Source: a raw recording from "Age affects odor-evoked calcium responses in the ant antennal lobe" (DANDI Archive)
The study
The authors image the antennal lobe of living clonal raider ant workers (Ooceraea biroi, clonal line B) during odour delivery, and ask whether odour coding differs between ants about two weeks old (nurse-like) and two months old (forager-like). Odours are five general odorants and two alarm pheromones at 3% or 48%; paraffin oil is the solvent.

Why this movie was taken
It is one recording of many, not chosen for what it shows: a 61-day-old ant given 3% 3-hexanone, a general odorant, triggered from 2.4 to 7.4 s. GCaMP6s reports calcium in Orco-positive olfactory sensory axons in the glomeruli. Right antennal lobe; up is lateral, right is anterior. Top row: mean of 4 planes 25-70 µm deep; bottom: 4 planes 85-130 µm deep. Left: fluorescence. Right: dF/F against the first 3 volumes (dark grey none, brighter a rise, black a fall). 40 volumes, 1.21 s apart, 0 to 47.18 s; 0.385 µm per pixel. Only 8 of 33 planes are used, so some glomeruli are missed. Planes are aligned in x and y only; depth motion can cause flicker or mottling, and bleaching slow dimming. Contrast differs between rows.

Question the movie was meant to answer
Does calcium in these axons change around the odour, and if so where, when and in which direction?

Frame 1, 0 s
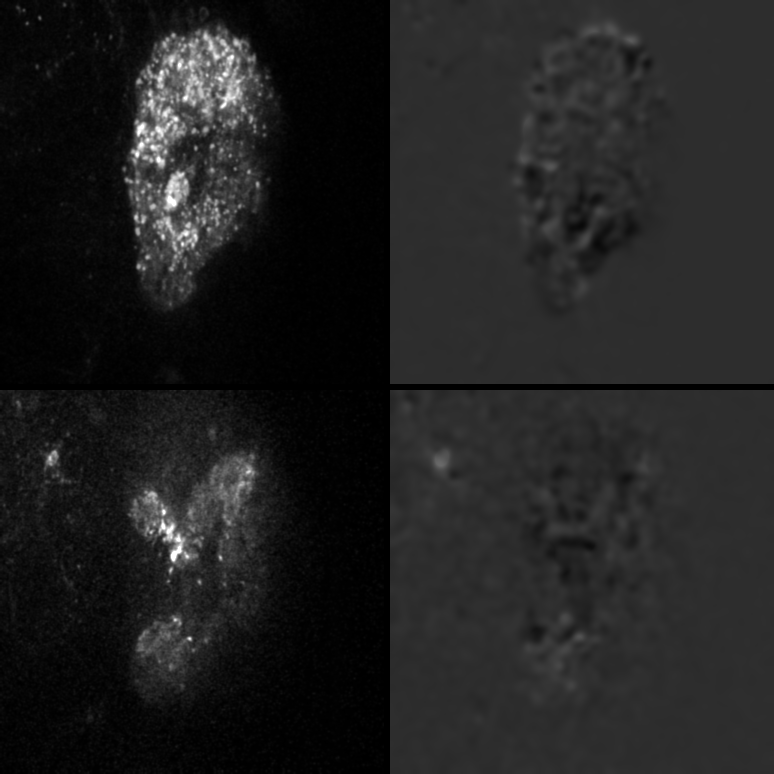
Olfactory sensory neurons in this ant's antenna send their axons into the antennal lobe, where axons from neurons sharing a receptor generally converge on a glomerulus. Each receptor pairs with Orco to form an odour-gated cation channel. When odour opens it, the neuron depolarises and spikes invade the axon terminals, where voltage-gated calcium entry drives transmitter release onto projection neurons and local interneurons. GCaMP6s reports that presynaptic calcium, with a decay of about a second or more. Clonal raider ants have around 500 glomeruli, and in other work general odorants excite only small subsets, so 3% 3-hexanone should test a sparse code, here in an old, forager-like worker.

The lobe is now at rest, 2.4 s before the odour trigger. Labelled axons fill the superficial neuropil with dense puncta, probably terminals and varicosities, around one compact bright glomerulus-like tuft. Deeper, they separate into a posterior cluster joined to bright fibres, a larger anterior-lateral group and a medial group. This resting brightness mixes reporter expression, axon density and basal calcium, so it does not identify active glomeruli. The dF/F shows only fine paired rises and falls, more like slight tissue movement than glomerular activity; this frame also belongs to its own baseline, which keeps changes small.

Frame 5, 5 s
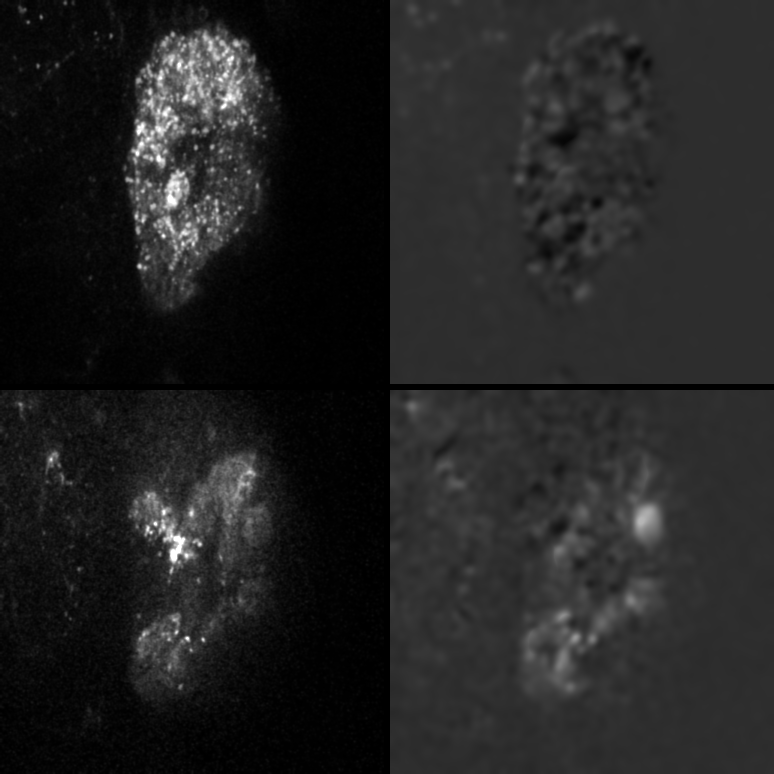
Receptor neurons feeding one deep glomerulus have probably begun responding to 3-hexanone. Calcium in their axons rises in a compact, smooth-edged patch at the anterior margin, just medial to the tip of the anterior-lateral group. The rise is barely visible about 1.2 s after the trigger and strong by the next volume; odour travel to the antenna, calcium build-up and slow GCaMP6s kinetics could all contribute to the delay. The patch was dim at rest and now also stands out in raw fluorescence, supporting the view that resting brightness does not predict responsiveness.

Axons in the medial group and a band running from it to the anterior margin also brighten, more weakly. The band may hold additional responding glomeruli or incoming axons, but the medial group had flickered before the odour, so depth motion may contribute there. Superficial axons, including the bright tuft, show only mottling, so the clear response is local and deep, as a sparse code would predict.

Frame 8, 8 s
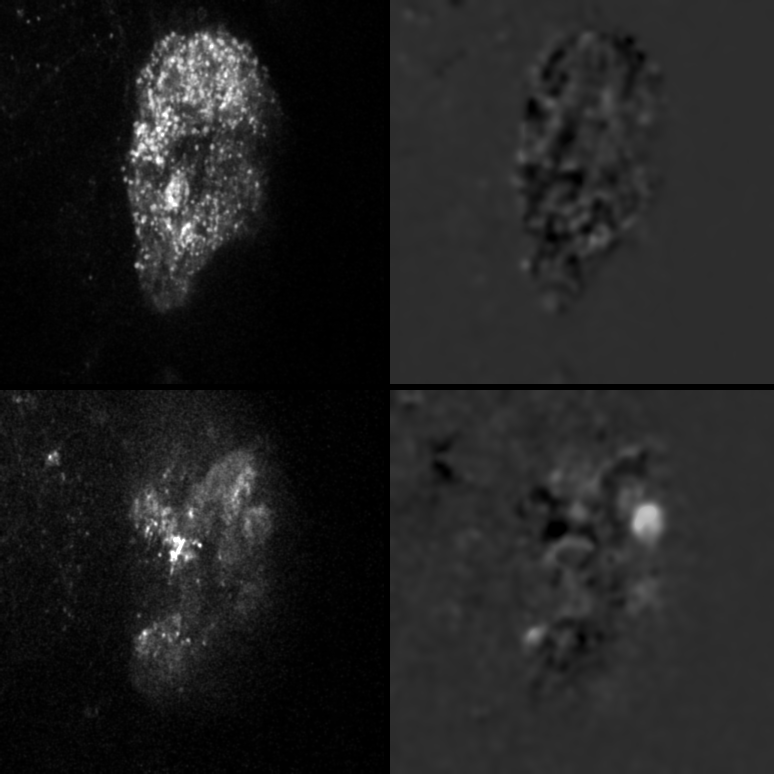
The receptor axons in the anterior glomerulus keep gaining calcium for almost the whole odour pulse. Their signal climbs from about 65% above baseline at 5 s to a peak near 90% at 7 s, then eases only to about 80% at 8.5 s. Sustained firing with little visible adaptation probably keeps calcium channels opening in these terminals, although slow GCaMP6s could smooth over a modest decline. At 8.5 s the trigger has been off for only 1 s, so residual odour and slow indicator decay could both sustain the signal.

The weaker rise in the medial group and the band holds until about 7 s, then returns to baseline within one volume; only the anterior end of the band, at the lobe margin, keeps part of its rise. Light-dark edges appear around the anterior-lateral group and central fibres in the same volume, so a depth shift probably contributes. Odour offset could also lower calcium there. A compact fall also deepens where the posterior cluster meets the central fibres. It had begun by 2.4 s, as the odour was only being triggered, and its puncta change arrangement, so creeping displacement explains it better than inhibition. These disturbances barely alter the anterior glomerulus, which strengthens the case for real calcium entry there. Superficial axons still show only mottling, now with more falls.

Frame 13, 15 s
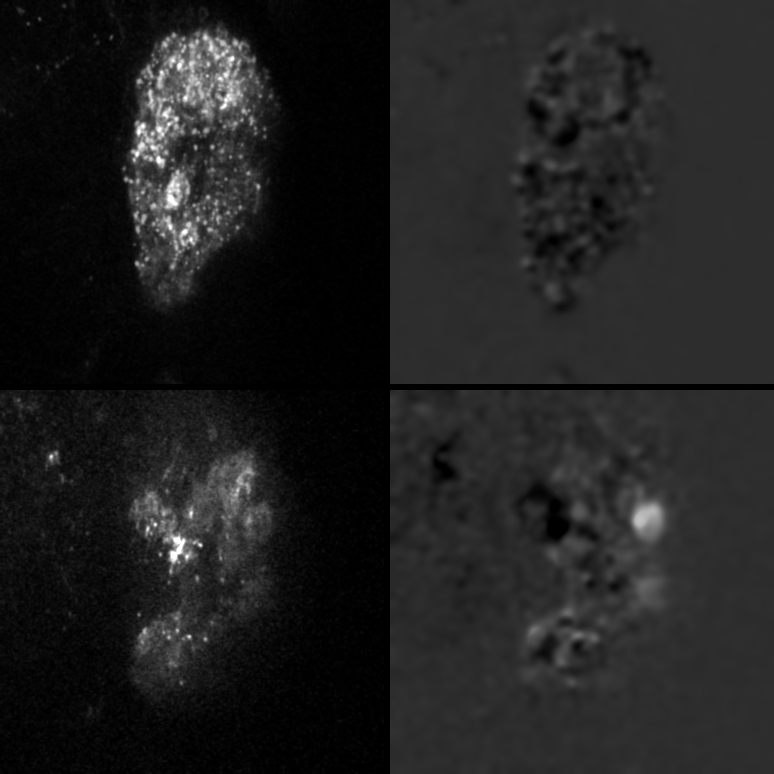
The receptor axons in the anterior glomerulus still hold calcium high about 7 s after the trigger ended: their signal stays 80-85% above baseline until 13 s and first dips, to about 73%, at 14.5 s. GCaMP6s decay alone should have removed much more of the signal by now, so calcium probably still enters these terminals. Residual odour in the airstream or slow clearance of 3-hexanone from the sensilla could keep the receptors open; prolonged firing after the odour is another possibility. In fly receptor axons most rises fade rapidly after the odour, although some are prolonged (PMC5960692).

A second, weaker patch farther medially on the anterior margin becomes compact by about 10 s, reaches about 30% at 13 s and is slightly fainter now. It lies at the anterior end of the earlier band, yet exceeds the rest of the band by 10-20% between 11 and 14.5 s, so this end probably contains a weakly responding glomerulus.

The medial group flares at about 11 s, then returns to light-dark texture. The fall where the posterior cluster meets the central fibres keeps deepening, and another persists at an isolated spot outside the main neuropil. Displacement explains these better than inhibition: puncta rearrange, and this ant shows a similar fall near the same place in a trial with isopropanol. Superficial axons show no coherent response.

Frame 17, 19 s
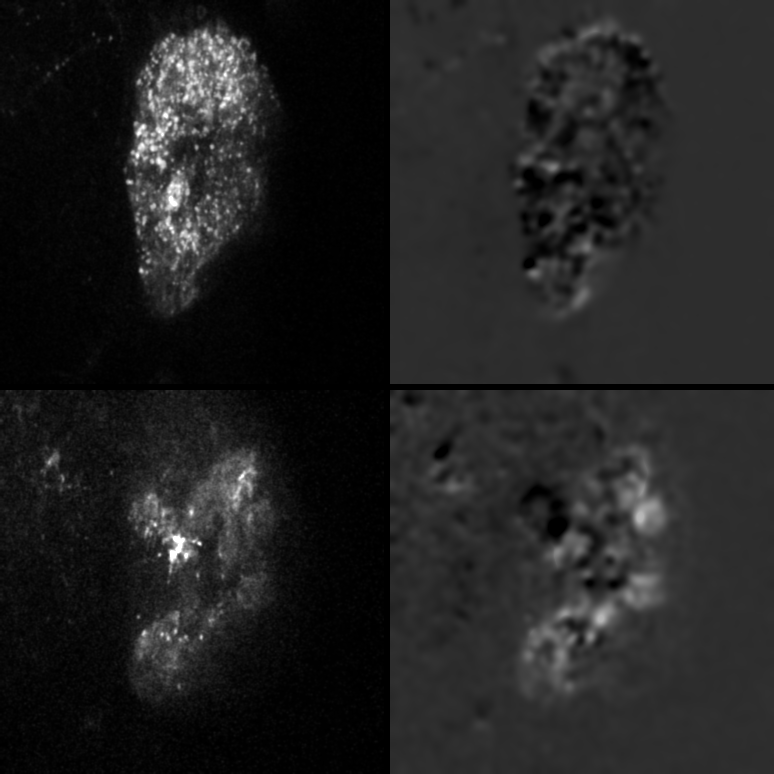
The receptor axons in the anterior glomerulus are now losing calcium: their signal, 80-85% above baseline until 13 s, is down to about 65% at 16-17 s and to 50-55% at 18-19 s, almost 12 s after the trigger ended. Less receptor firing as residual 3-hexanone clears would let pumps and exchangers lower terminal calcium. The first part of this fall precedes the larger tissue movement, which supports real clearance; the second step comes while the lobe is moving, so part of it could be the glomerulus shifting out of the sampled planes.

From 17 s, and most clearly at 19 s, the second anterior patch, the band leading to the medial group, the medial group itself and the tip of the anterior-lateral group brighten together. Meanwhile the superficial neuropil gains bright rims at its lateral and medial ends, and its medial tip extends. Such joint changes suggest the lobe is moving or deforming rather than many receptor types firing. The band's return long after the odour weakens its earlier reading as an odour response; the second patch remains a plausible but less certain responder.

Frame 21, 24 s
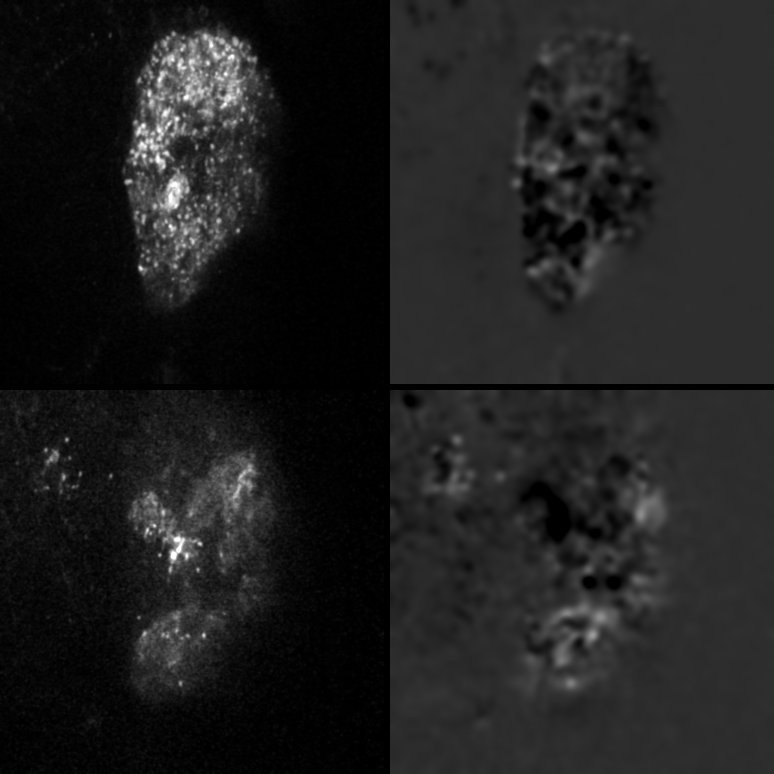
The receptor axons in the anterior glomerulus are clearing calcium slowly and in steps. Their signal stays at 50-55% until about 22 s, then falls over the next two volumes to about 27%, yet remains above baseline almost 17 s after the trigger. GCaMP6s decay cannot explain so long a tail; lingering 3-hexanone or prolonged firing still could. A pause followed by a sudden drop is not what steady pumping alone would give, so tissue movement probably shapes the steps within an underlying decline.

The lobe is also shifting again. By 24 s, the rise beside the central fibres disappears and the fall over the posterior cluster spreads. In the isolated spot outside the main neuropil, the puncta rearrange. The superficial neuropil's medial tip retracts as its lateral rim fades. Axons in the second patch, band and medial group dim together, which fits movement out of the sampled planes better than coordinated silencing. The anterior glomerulus's latest drop may therefore mix calcium clearance with displacement.

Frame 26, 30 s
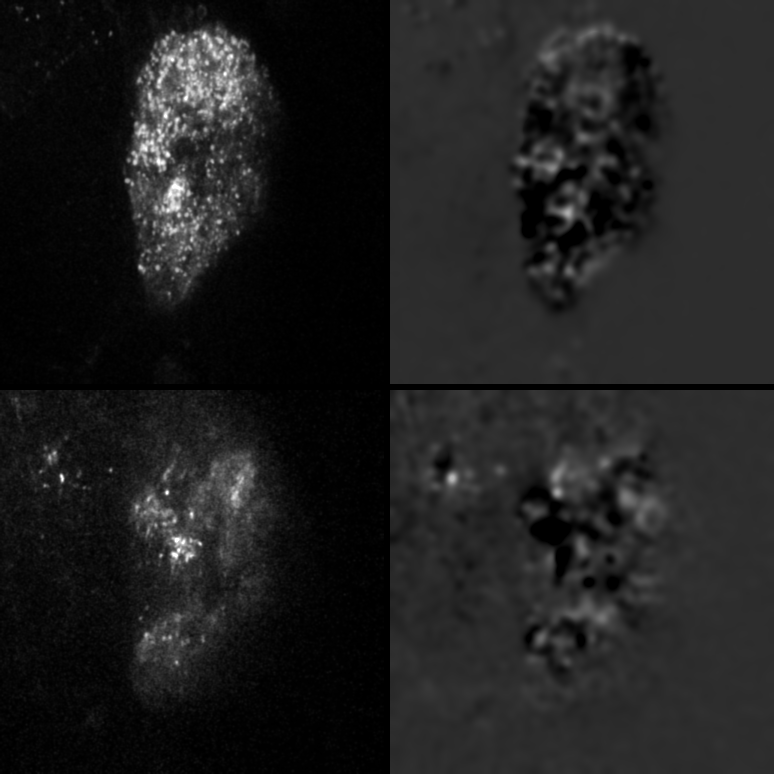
The receptor axons in the anterior glomerulus keep a slowly shrinking calcium excess: it eases from about 25% at 25 s to about 16% at 30 s, as their patch pales and becomes patchy almost 23 s after the trigger. This very gradual decline fits receptor drive waning as residual 3-hexanone clears, though the glomerulus's broken outline suggests that displacement also contributes.

Most other changes probably come from the lobe moving. The largest comes at 25 s, when the superficial axons change their pattern almost throughout and much of that neuropil falls below baseline for one volume, while the deep axons barely change. So sudden and brief a fall, confined to the shallow planes, fits a jerk during part of the depth scan better than inhibition. New puncta and an oblique strand then appear lateral to the posterior cluster at 27 s, weaken by 29 s and return at 30 s, and the superficial tuft and lateral rim switch appearance in step with them. Muscle contraction or haemolymph pulsation could drive this. The medial group fades unevenly, rebounds at 29 s and drops again, which weakens any case for odour-evoked firing there. The second anterior patch is now only faint streaks.

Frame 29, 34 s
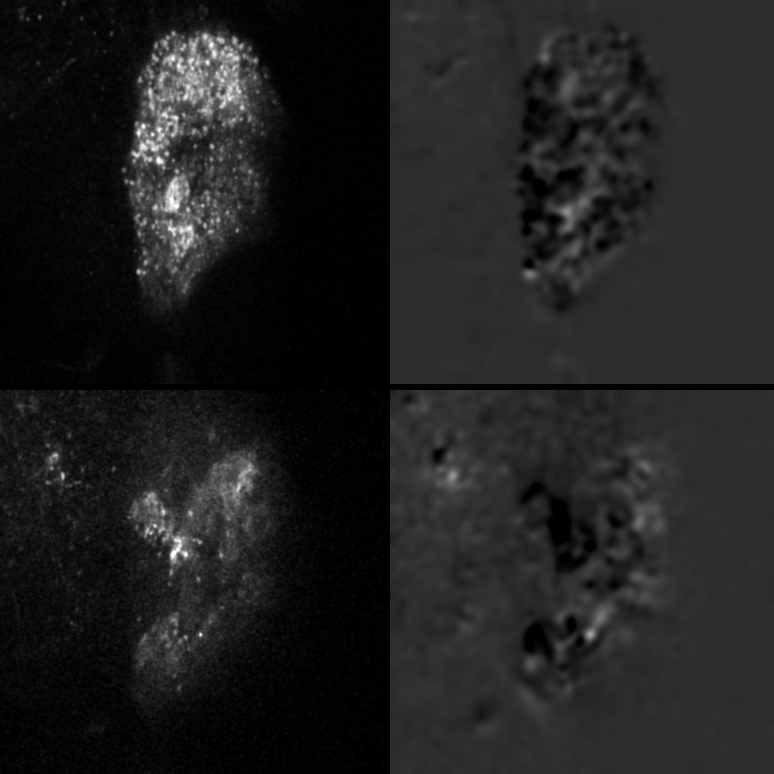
The receptor axons in the anterior glomerulus hold a small calcium excess more than 26 s after the trigger. Their patch stays nearly level through 33 s and is only slightly smaller and paler at 34 s, so any further clearance is now slow. Weak residual receptor drive could explain this, but at this amplitude displacement could equally maintain or shrink the signal.

The lobe itself is still moving. The strand lateral to the posterior cluster fades at 31 s and is lost by 33 s, while the cluster becomes a rounder, more clearly outlined glomerulus-like knot and its fibres take on a branched form. Superficially, the tuft sharpens and a second appears medial to it without a matching compact calcium rise, as expected if different glomeruli enter the sampled planes. The band beside the medial group brightens until 33 s, then narrows and fades as the group's posterior part falls below baseline. Such opposite, neighbouring changes favour displacement over a late odour response.

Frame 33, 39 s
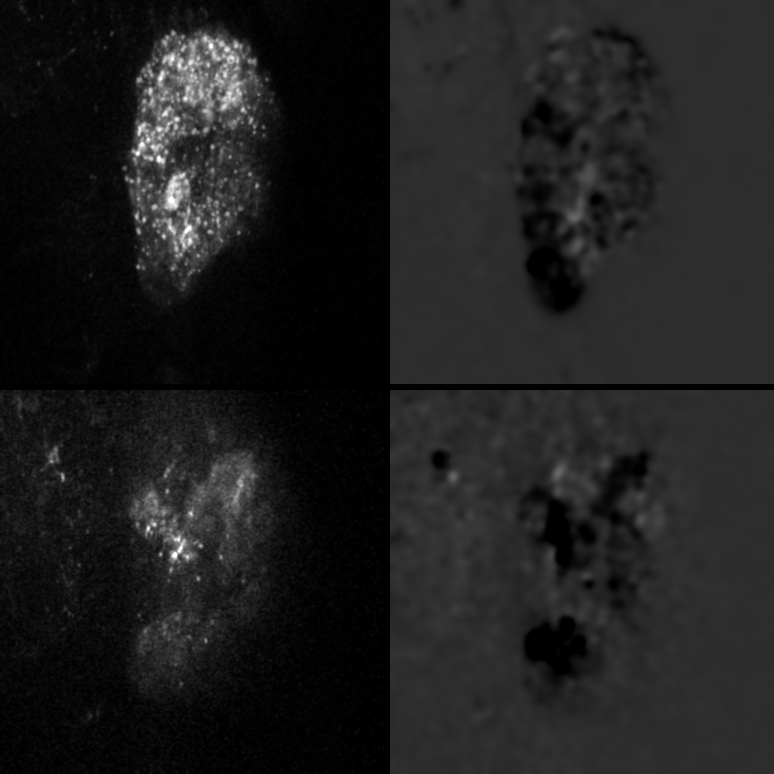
The lobe has probably moved or deformed abruptly again, taking signal from several groups of receptor axons at once. Up to 36 s the anterior glomerulus keeps its small calcium excess, still about 17-20%. Within the next volume its patch almost vanishes, as the medial group, the band and the tip of the anterior-lateral group fall together; only a faint patch is left at 39 s. Pumps clearing calcium in one glomerulus would not dim its neighbours in step, so this drop cannot be taken as the end of the odour response.

Widespread presynaptic inhibition could lower calcium across receptor types, but the medial group, which had already slipped about 10% below baseline by 35 s, also loses distinct puncta, while the strand lateral to the posterior cluster returns and the cluster loses its round outline. The superficial medial tip falls sharply one volume later, by 39 s, directly above the deep medial group. Movement partway through a depth scan, or uneven deformation, could explain that lag; something overlying this end of the lobe and blocking light is another possibility.

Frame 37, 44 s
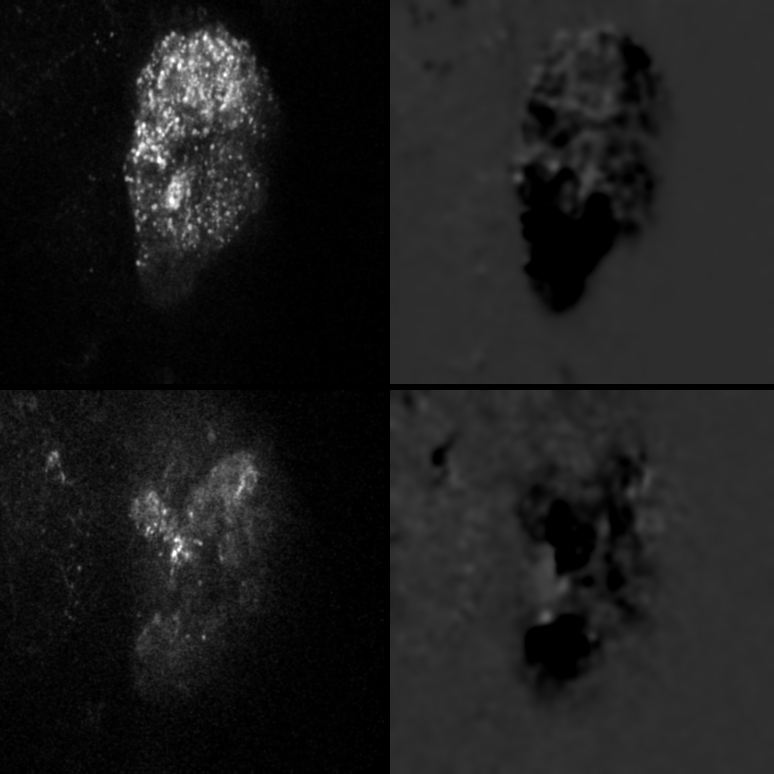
The medial end of the lobe is losing signal unevenly, probably through movement or blocked light rather than a change in receptor-axon calcium. In the superficial neuropil, the fall spreads from the medial tip at 41 s, largely reverses outside the tip by 42 s, then returns more widely at 44 s, reaching the bright tuft. Its puncta and the second tuft fade to less than half their brightness, but the outline of the tip stays in place as a dim ghost while lateral axons keep their texture. The fall lies directly above the deep medial group, which stays dark and dims and partly recovers in step with it. Tissue rocking through the planes would be expected to exchange signal between depths; a shared loss in one column fits local tilt, or something overlying the lobe, better. Presynaptic inhibition cannot be excluded, but it would not be expected to follow one column through both depths. At one volume per 1.2 s, a faster pulsation or muscle rhythm could be aliased.

Deeper axons elsewhere shift too: the strand lateral to the posterior cluster is lost by 40 s, the cluster looks rounder, and a faint smooth rise appears medial to the central fibres at 44 s. Receptor axons in the anterior glomerulus show at most a faint excess, too close to this motion to tell lingering response from baseline.

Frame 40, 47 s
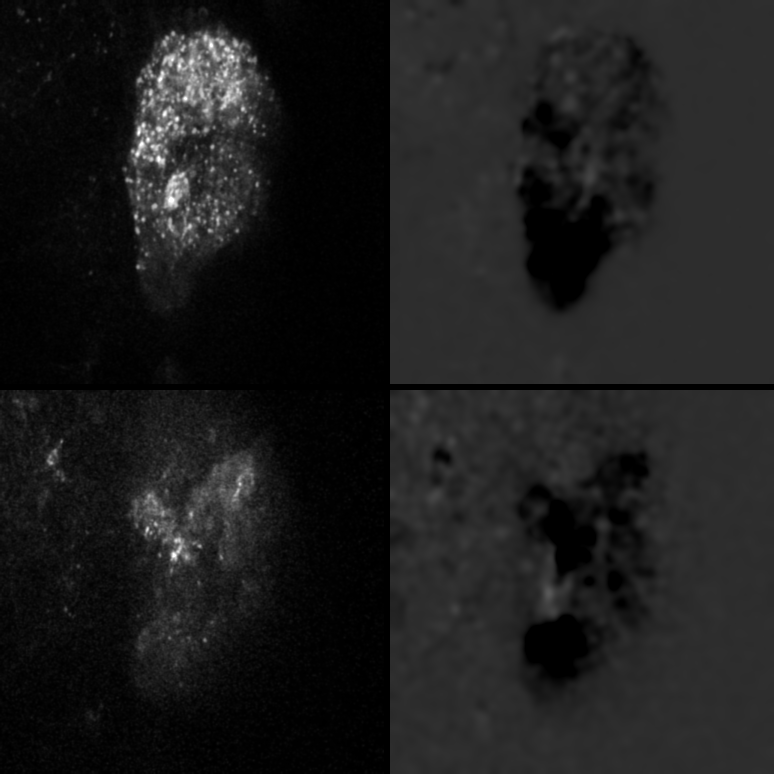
The medial end of the lobe stays dark and unsteady to the end of the recording. In the superficial neuropil, the fall shrinks toward the medial tip at 45 s, then spreads again by 46-47 s, while the tip itself never recovers. The deep medial group beneath it also stays far below baseline. A faint smooth rise medial to the deep central fibres weakens and returns, but it is much too small to be the missing medial signal, so local tilt or blocked light is likelier than simple exchange between depths.

Receptor axons in the anterior glomerulus no longer show a calcium excess. They may finally be back near rest, but the neighbouring anterior-lateral tip is also about 20% below baseline by 46 s, so displacement could hide a small remainder.

Overall, 3-hexanone probably evoked one strong, sustained, slowly clearing calcium rise in a single deep glomerulus, perhaps with a weaker second beside it. A repeat of the odour in this ant excites the glomerulus at the same place and again clears slowly, whereas isopropanol does not excite it, which supports an odour-specific response. No fall convincingly shows inhibition. This fits sparse coding, although unsampled planes may hold other responders, and one ant cannot reveal an effect of age.

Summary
Each odour receptor pairs with Orco to form a channel. When odour opens it, the sensory neuron fires, and calcium enters its axon terminals in the antennal lobe and drives transmitter release. Axons sharing a receptor generally converge on one glomerulus, so odour identity becomes a spatial pattern.

At 0 s the axons were at rest. About 1.2 s after the 2.4 s trigger, calcium began rising in one deep glomerulus at the anterior margin, medial to the tip of the anterior-lateral group. It climbed to about 90% above baseline at 7 s, held 80-85% until 13 s, and fell in steps to about 65% at 16 s, 50-55% at 18-22 s and 15-25% from 25 to 36 s. A weaker medial neighbour became distinct by 10 s and had faded to streaks by 30 s. Slowly clearing odour or prolonged firing probably sustained both. From about 17 s the lobe moved increasingly, with a brief superficial jerk at 25 s; at 37 s an abrupt change obscured the recovery, and by 47 s no excess remained.

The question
Largely answered for the strongest responder. Calcium clearly rises around the odour in one deep anterior glomerulus: onset is about 3.6 s, the peak about 7 s, and the decline begins at about 14 s. In a repeat of 3% 3-hexanone in this ant, a glomerulus at the matching place responds with the same onset (peak near 80%), while 3% isopropanol evokes no rise there; this argues against an air-puff artefact, although no solvent trial was examined. A second anterior glomerulus probably responds weakly (10-15 s here, at most about 10% in the repeat). The superficial axons show no coherent odour-locked rise. No decrease can be assigned to the odour: the fall where the posterior cluster meets the central fibres began by 2.4 s and a similar one occurs with isopropanol, and later falls come with rearranged puncta or a shared loss at both depths. The return to baseline cannot be timed after 36 s, and unsampled planes may hide other responders.

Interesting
1. The main response far outlasts the trigger. Odour may linger in the airstream or sensilla, or the neurons may keep firing. The repeat also keeps about 30% at 24 s, and the strongest responses to 3-hexanone in three other ants outlast the odour too, so I am confident of the persistence but not of its cause. In fly receptor axons most rises fade rapidly after odour offset (PMC5960692). Measure odour with a photoionisation detector while recording from sensilla.

2. The responding glomerulus was dim at rest, whereas the bright superficial tuft did not respond. Low basal calcium could leave more room for a rise, but axon density or reporter expression could differ instead. The contrast is clear, its meaning speculative. Co-express a calcium-insensitive red protein and compare many glomeruli and odours.

3. From about 37-39 s, axons at the medial end lose signal in the same column both superficially and deep, largely in step, and remain low at 47 s while the outline of the tip stays visible. A simple depth shift should exchange signal between depths, so local tilt or something overlying the lobe and blocking light is likelier; presynaptic inhibition about 30 s after the odour is possible but weakly supported. Use a red structural marker with faster volumes, muscle recordings, solvent trials and GABA-receptor blockers.

